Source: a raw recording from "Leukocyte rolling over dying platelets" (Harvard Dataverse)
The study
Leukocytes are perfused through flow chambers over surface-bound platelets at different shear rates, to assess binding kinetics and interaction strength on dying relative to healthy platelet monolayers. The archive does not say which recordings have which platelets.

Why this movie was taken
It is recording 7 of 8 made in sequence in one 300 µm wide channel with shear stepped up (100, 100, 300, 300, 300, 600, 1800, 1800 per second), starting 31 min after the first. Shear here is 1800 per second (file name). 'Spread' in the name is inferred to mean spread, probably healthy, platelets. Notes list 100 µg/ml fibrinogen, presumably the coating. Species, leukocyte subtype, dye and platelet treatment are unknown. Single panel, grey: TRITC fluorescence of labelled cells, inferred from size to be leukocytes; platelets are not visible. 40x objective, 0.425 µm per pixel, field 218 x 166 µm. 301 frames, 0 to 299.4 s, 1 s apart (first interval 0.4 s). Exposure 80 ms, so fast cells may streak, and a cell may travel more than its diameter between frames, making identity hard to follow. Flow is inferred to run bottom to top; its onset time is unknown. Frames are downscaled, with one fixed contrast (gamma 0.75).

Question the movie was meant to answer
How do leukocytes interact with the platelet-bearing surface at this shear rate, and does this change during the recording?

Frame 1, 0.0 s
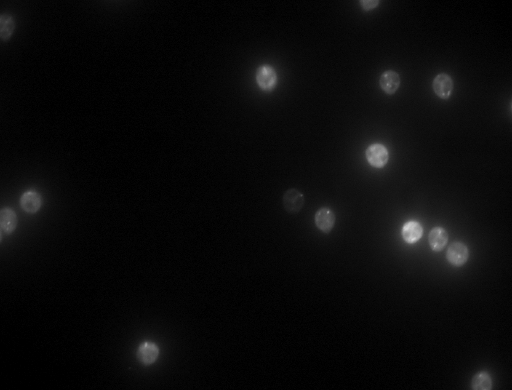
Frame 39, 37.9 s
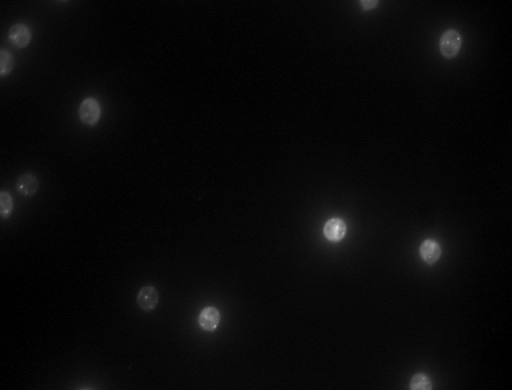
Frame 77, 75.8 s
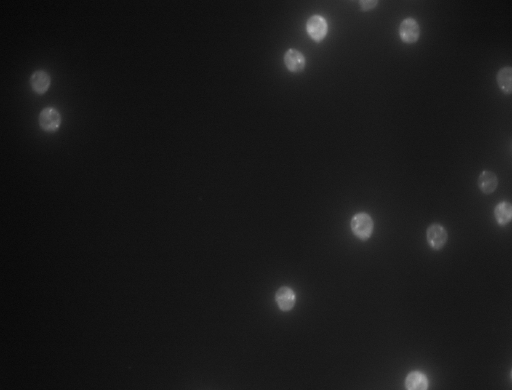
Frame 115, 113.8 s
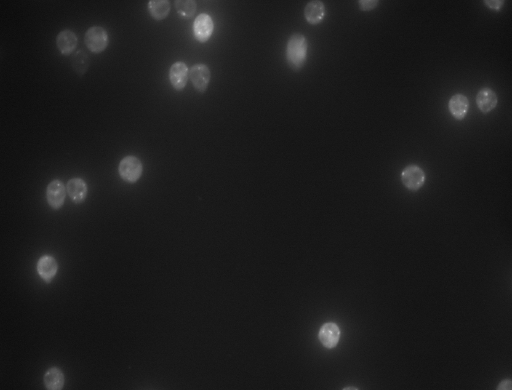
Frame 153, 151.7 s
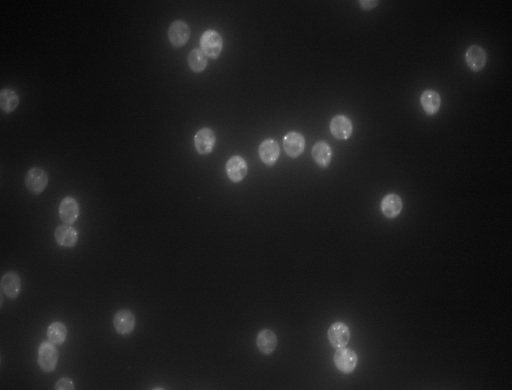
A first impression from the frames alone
Rolling flux rises about 3.5-fold at constant nominal shear without lasting slowing or arrest. Visible cells go from about 16 (minimum about 7 near 13 s) to the upper 50s, and mid-field crossings from about 33 to 116 per 30 s. One-second speeds stay centred near 9-11 µm/s. The wall therefore carries many more rollers without measurable loss of braking, so its ligand is not saturated or masked here. More suspended cells, better capture upstream, or a slow recovery of the near-wall cell layer after the shear step could each explain the rise. If only arrival counts were scored, it could be mistaken for increasing adhesiveness.

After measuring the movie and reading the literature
More rolling cells, similar speed, at constant shear
Over five minutes at one high flow setting, three to four times as many white blood cells come to roll through this one field while their typical speed stays near 10 µm per second (at most slightly slower), and the same filling-in is seen in the preceding lower-shear recording; why more cells arrive was not measured.

The cause of the rise cannot be settled here: upstream flux, free-cell concentration at 1800/s and ligand density were not recorded, and the second 1800/s recording could not be opened. The observation itself holds, in one field of one channel.

Detected rollers climb from about 12 in the first half minute, through a trough of 4, to 51 in the last, with a peak of 57. The last/first minute ratio is 3.5 [2.7, 4.6] for count and 3.3 [2.6, 4.4] for flux, and barely depends on detection threshold.

Cells move about a diameter or more between frames, so speed was measured without identities. Means lie between 9.3 and 11.8 µm/s per half minute with no monotonic trend. The last minute differs from the first by -0.55 µm/s [-1.19, +0.26]; the fastest steps (25-55 µm/s) fall from 4.6-7.2% to 1.8%, and the share of detections that could be paired falls from 86% to 75%. Simulated crowding returned known speeds within about 5%. The claim is therefore 'no slowing greater than about 12%', not 'no slowing'. Arrest was not seen among counted cells.

One frame per second can hide brief stops and makes identities uncertain. Downscaling, the fixed contrast and excerpting cannot create a 3.5 fold count change: every frame was used and cell contrast stayed level.

That ligand is not saturated or masked is a reasonable inference within this density range, but untested.

Where do the extra cells come from? Density is similar from upstream to downstream edge, and apparent appearances and disappearances nearly balance (243, 228), although most inspected were cells that had moved fast or been misdetected. Most extra cells probably roll in. In 1 of 3 other movies, at 600/s, the count also rises, 3.5 to 13.5, steeply near 150-180 s; at 300/s the rise is small or absent. Free-cell streaks were commoner in the second 300/s recording than the first, but only about 2 of 10 and 6 of 10 sampled hits looked real.

I lean towards rising delivery upstream, with slow filling of a long channel as the main rival. Recruitment by rollers is not favoured: cells are mildly clustered (1.08-1.33 times a shuffled null) but not increasingly so.

The record reports no such measurement. The nearest opened paper, PMC5663538, separates rolling extent, speed and arrival time; what remains is this time course on a platelet-bearing surface. Its use is cautionary: roller counts in this series should not be compared between shear rates without correcting for time and delivery.

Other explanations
1) Kinematic build-up (about 30%): constant capture along a channel, with cells rolling at 10 µm/s, fills it over L/v (about 17 min for an assumed 10 mm). For: steady speed; growth per unit shear similar at 600/s and 1800/s (ratio about 1.2 from slopes). Against: steep rise at 150-180 s in the 600/s movie; little growth at 300/s. Test needed: several positions along the channel; not available.
2) Better capture upstream: stickier surface, or rollers capturing free cells (about 15%). For: neighbours within 11-45 px exceed a time-shuffled null 1.08-1.33 fold; a late slowing of up to 12% and loss of the fastest steps (4.6-7.2% to 1.8%) would fit. Against: the neighbour excess does not grow as cells accumulate (1.33, 1.32, 1.27, 1.08, 1.17), though uneven arrival would also cause it.
3) Pump or flow drift (about 5%): would fit the 10-15% speed wander and any late slowing, cannot alone give 3.5 fold flux.
4) Detection, focus or bleaching (under 2%): ratio unchanged across thresholds. A one-second background step near frame 59, partly reversed near frame 120, leaves the count unchanged (22, 22, 20).

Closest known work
PMC5663538 (opened, passages read), nearest: cells perfused over P-, E- or L-selectin in a microfluidic channel. Same: extent of rolling, rolling speed and arrival time are separate readouts, and arrival at the far end depends on residence time. Differs: a pulse of cells, recombinant selectin, 0.5-1.5 dyn/cm2; no rise under continuous perfusion at constant shear in the passages read. Left as new: only this time course on a platelet-bearing surface at 600 and 1800/s, in one channel.
PMC4928115 (opened, passages read): mouse neutrophils on P-selectin at 10 dyn/cm2; tether breaks give microjumps. Same: rolling with jumps at high shear. Differs: no flux time course in the passages read.
PMC3433404: tried, not in the open collection.
PMC6527602 (L-selectin review): title and opening only, not opened.
That roller number follows cell delivery while speed reflects bond mechanics is established knowledge, not a test by a paper found here.

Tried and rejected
First linker, narrow gate, truncates speeds near 3.8 and 15.7 µm/s; replaced by wider linking and identity-free pair excess. Background brightness as a proxy for suspended cells: rejected for the step near frame 59 and halo from rollers. Streak counts at 1800/s: rejected; at 300/s suggestive only. In-field capture count: not a valid tethering rate. Growing clustering: not found. Speed by lateral third: no consistent fall. Recording 8 could not be opened.

